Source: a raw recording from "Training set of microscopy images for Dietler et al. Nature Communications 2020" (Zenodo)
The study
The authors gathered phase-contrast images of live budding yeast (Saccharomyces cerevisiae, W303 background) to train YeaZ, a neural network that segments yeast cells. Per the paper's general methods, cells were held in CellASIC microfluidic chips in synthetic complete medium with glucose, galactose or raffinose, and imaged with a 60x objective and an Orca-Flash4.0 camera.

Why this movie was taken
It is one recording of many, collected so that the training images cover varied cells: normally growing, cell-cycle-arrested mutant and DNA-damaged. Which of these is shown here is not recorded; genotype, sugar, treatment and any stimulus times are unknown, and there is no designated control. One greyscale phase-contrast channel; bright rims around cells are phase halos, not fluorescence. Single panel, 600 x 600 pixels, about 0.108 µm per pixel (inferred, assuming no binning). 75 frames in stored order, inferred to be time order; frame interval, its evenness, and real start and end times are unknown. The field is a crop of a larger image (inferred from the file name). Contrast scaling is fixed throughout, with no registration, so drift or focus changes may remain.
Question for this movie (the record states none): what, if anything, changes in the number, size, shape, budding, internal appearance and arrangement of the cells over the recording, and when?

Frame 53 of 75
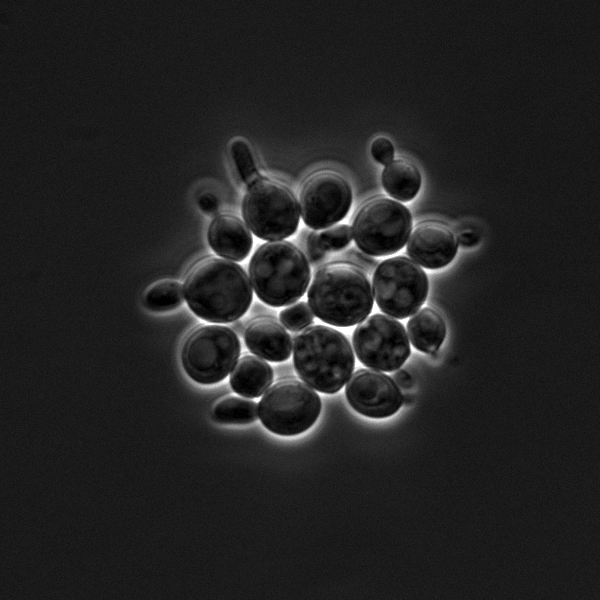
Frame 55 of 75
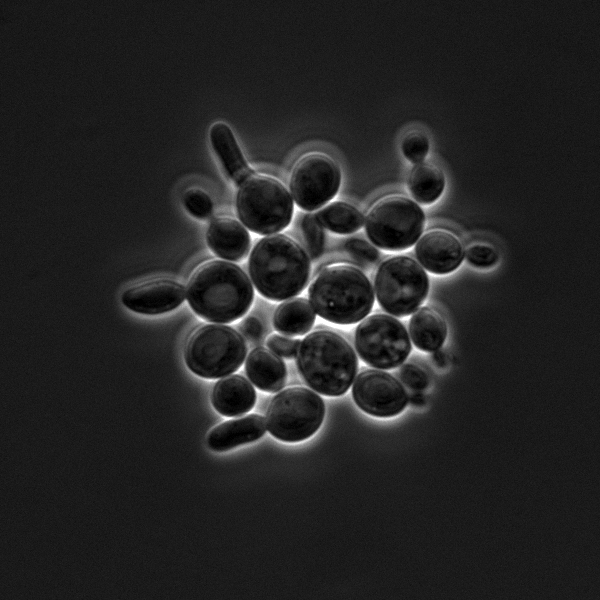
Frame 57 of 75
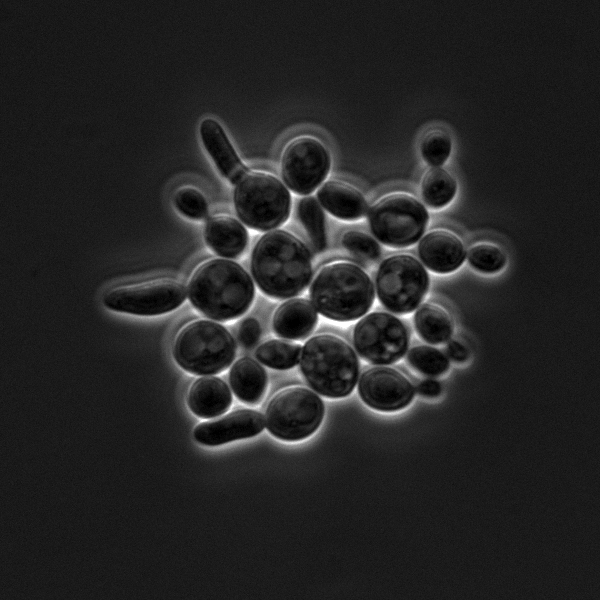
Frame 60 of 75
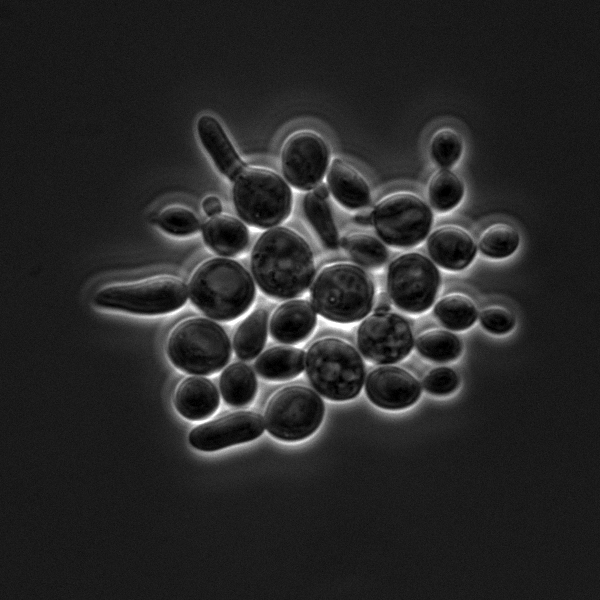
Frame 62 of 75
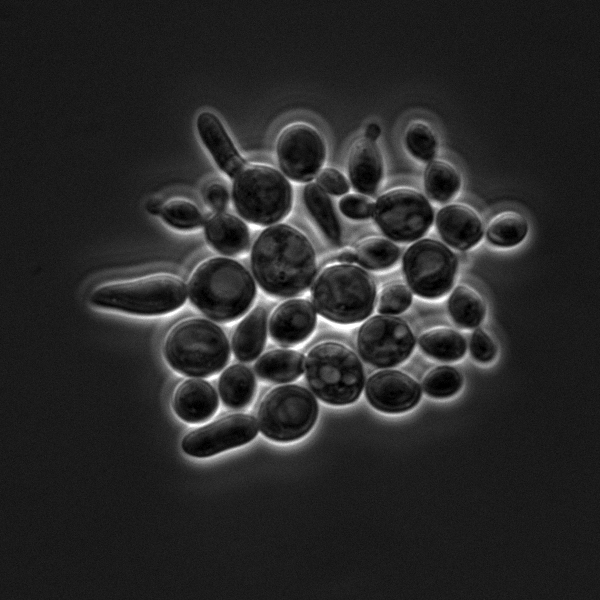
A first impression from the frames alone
Mothers with strongly elongated buds seem to stop at one bud while others bud again. Seen: the upper-left, far-left and bottom cells make long narrow buds at the burst, and I can assign no second bud to them by frame 75. The small left-hand and upper-right mothers start another bud at about frame 60, roughly ten frames after the burst. So elongation may mark a longer cycle, rather than being only a shape difference. Established: delayed Clb-Cdk1 activation or a morphogenesis checkpoint prolongs tip growth and delays mitosis. Inference: these three cells, all fairly large when released, may be held in G2 or mitosis. One interior tapered body near the far-left cell has an uncertain parent.

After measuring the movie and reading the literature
Long-budded mothers often stop; link not established
Three yeast cells that made rod-shaped buds were not seen to bud again, but a fourth long-budded cell probably did, at least one round-budded cell did not, and new budding all but ended across the colony a few frames later, so this movie cannot show that long buds mark a stalled cell.

The tests that would decide this, markers for the nucleus, bud neck and Clb2 in more colonies, cannot be run here. What follows is lineage and outline in one phase-contrast plane.

The colony stops making buds between frames 29 and 47, then 15 of 18 cells bud at about frames 48-54. The first reader noticed that three mothers with long narrow buds made no second one, and proposed that elongation marks a longer cycle, held in G2 or mitosis. The three mothers did make rods, 2.4-3.1 times longer than wide, and I see no second bud on any of them by frame 75.

The contrast with the other cells is less clean. A fourth elongated bud (2.6), tapered and interior, is best assigned to the upper-middle mother, and a new bud appears at that mother's pole at frame 60. The tapered daughter buds at frames 64-65. If that assignment holds, a long bud did not prevent prompt rebudding. But no neck is resolved, and the count depends on it: 1 of 4 elongated against 7 of 11 rounder mothers rebud (p = 0.28), while giving that bud to a mother that did not rebud makes it 0 of 4 (p = 0.08, or 0.03 with one more change). The lower-right mother, with a round bud, did not visibly rebud. The top-right mother, which I first counted with it, has a faint small body beside it from about frame 64 that may be a hidden second bud. So the association is neither established nor excluded.

Opportunity was also limited. Apart from that faint body I count the same 48 bodies at frames 68 and 75 (the paper reports 49 final cells), and none of 7 clear rebudders makes a third bud. Five of those 7 swell by 3% or more per frame after frame 69, two swell less, and several other mothers hardly grow. The far-left and bottom mothers grow from about frame 60, like a neighbour with no visible bud. That fits a return to G1 but does not rule out G2 or mitosis. The upper-left pair almost stops growing and may be unhealthy.

Inference, untested: a strain whose G1 cyclin is switchable. The source paper includes such cells and reports that continuous Cln2 elongates buds. The nearest opened paper, PMC2797597, reports budding and division after a Cln2 pulse followed by G1 arrest. Genotype and medium switches for this file are unrecorded.

The source paper used this recording to test tracking; the text I read does not link bud shape to rebudding. Cln2-driven elongation, and elongation with mitotic delay, are known. No other movie was available. I rate the finding low: accurate for three cells, undecided beyond them.

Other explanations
(1) G2/M or morphogenesis-checkpoint delay in B, G and Q, about 25%. For: 0 of 3 rebud, and 0 of 4 or 0 of 5 under other parentages; delayed mitosis with elongation is known. Against: C as read, and the tapered daughter budding at f64-65. Mother growth in G and Q from f60 resembles unbudded H, but depolarised G2/M cells could also grow. Needs nuclear and neck markers; cannot be run.
(2) Large size at release causes both elongation and slow cycling, overlapping with the best explanation, about 20% as the main cause. For: aspect ratio against mother area rho 0.51, p = 0.064. Against: large O, D and J rebud.
(3) B is a sick or stalled pair: neither body grows much after f60. Plausible for B only.
(4) Hidden second buds. The faint body by E shows this is real for crowded cells; less likely for peripheral B, G and Q, where none is visible at f75.
(5) Chance or assignment error: p from 0.28 to 0.007 depending on choices.

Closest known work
Nearest: PMC2797597 (opened at passages): cln1-3-delete MET3pr-CLN2 cells bud and divide after a Cln2 pulse, then arrest in G1; continuous Cln2 sends most new mass to the bud, a transient pulse does not. Same type of behaviour; it has known pulses plus neck and Whi5 markers. Left as new: only a per-cell link between bud aspect ratio and time to the next bud, which this movie does not establish.
PMC7665014 (opened): same recording and elongation measure, no rebudding analysis in the text read. PMC4016136 (opened at passages): model of MET3-CLN2 pulses in which cells skip pulses or bud twice; not about bud shape. PMC13721752 (opened at passages): OPTO-Cln2 arrest and release; says Cln2 overexpression gives elongated cells and slow proliferation, at strain level. PMC2714844 (opened at passages): mitotic delay and Swe1 linked to elongation. PMC7876276 (abstract only): morphogenesis checkpoint delays mitosis.

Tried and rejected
Cannot be run: nuclear, septin and Clb2 markers, SWE1 deletion, other colonies.
Dropped after rechecking: E as a firm round-budded non-rebudder (faint body); 'not supported' as the verdict, because the count depends on C.
Tested without a firm result: aspect class against mother rebudding (p 0.28 as read, 0.007-0.24 under alternatives); rank test (p 0.69-0.87); daughters (p 0.57); aspect against mother size (p 0.064); mother growth as a sign of G1, which does not separate G1 from depolarised G2/M.
Checked and negative: splice, repeated frames, drift. Automatic contours of several buds failed and were not used late. Searches for a single-cell elongation-against-rebudding study gave no direct match in titles and openings shown.

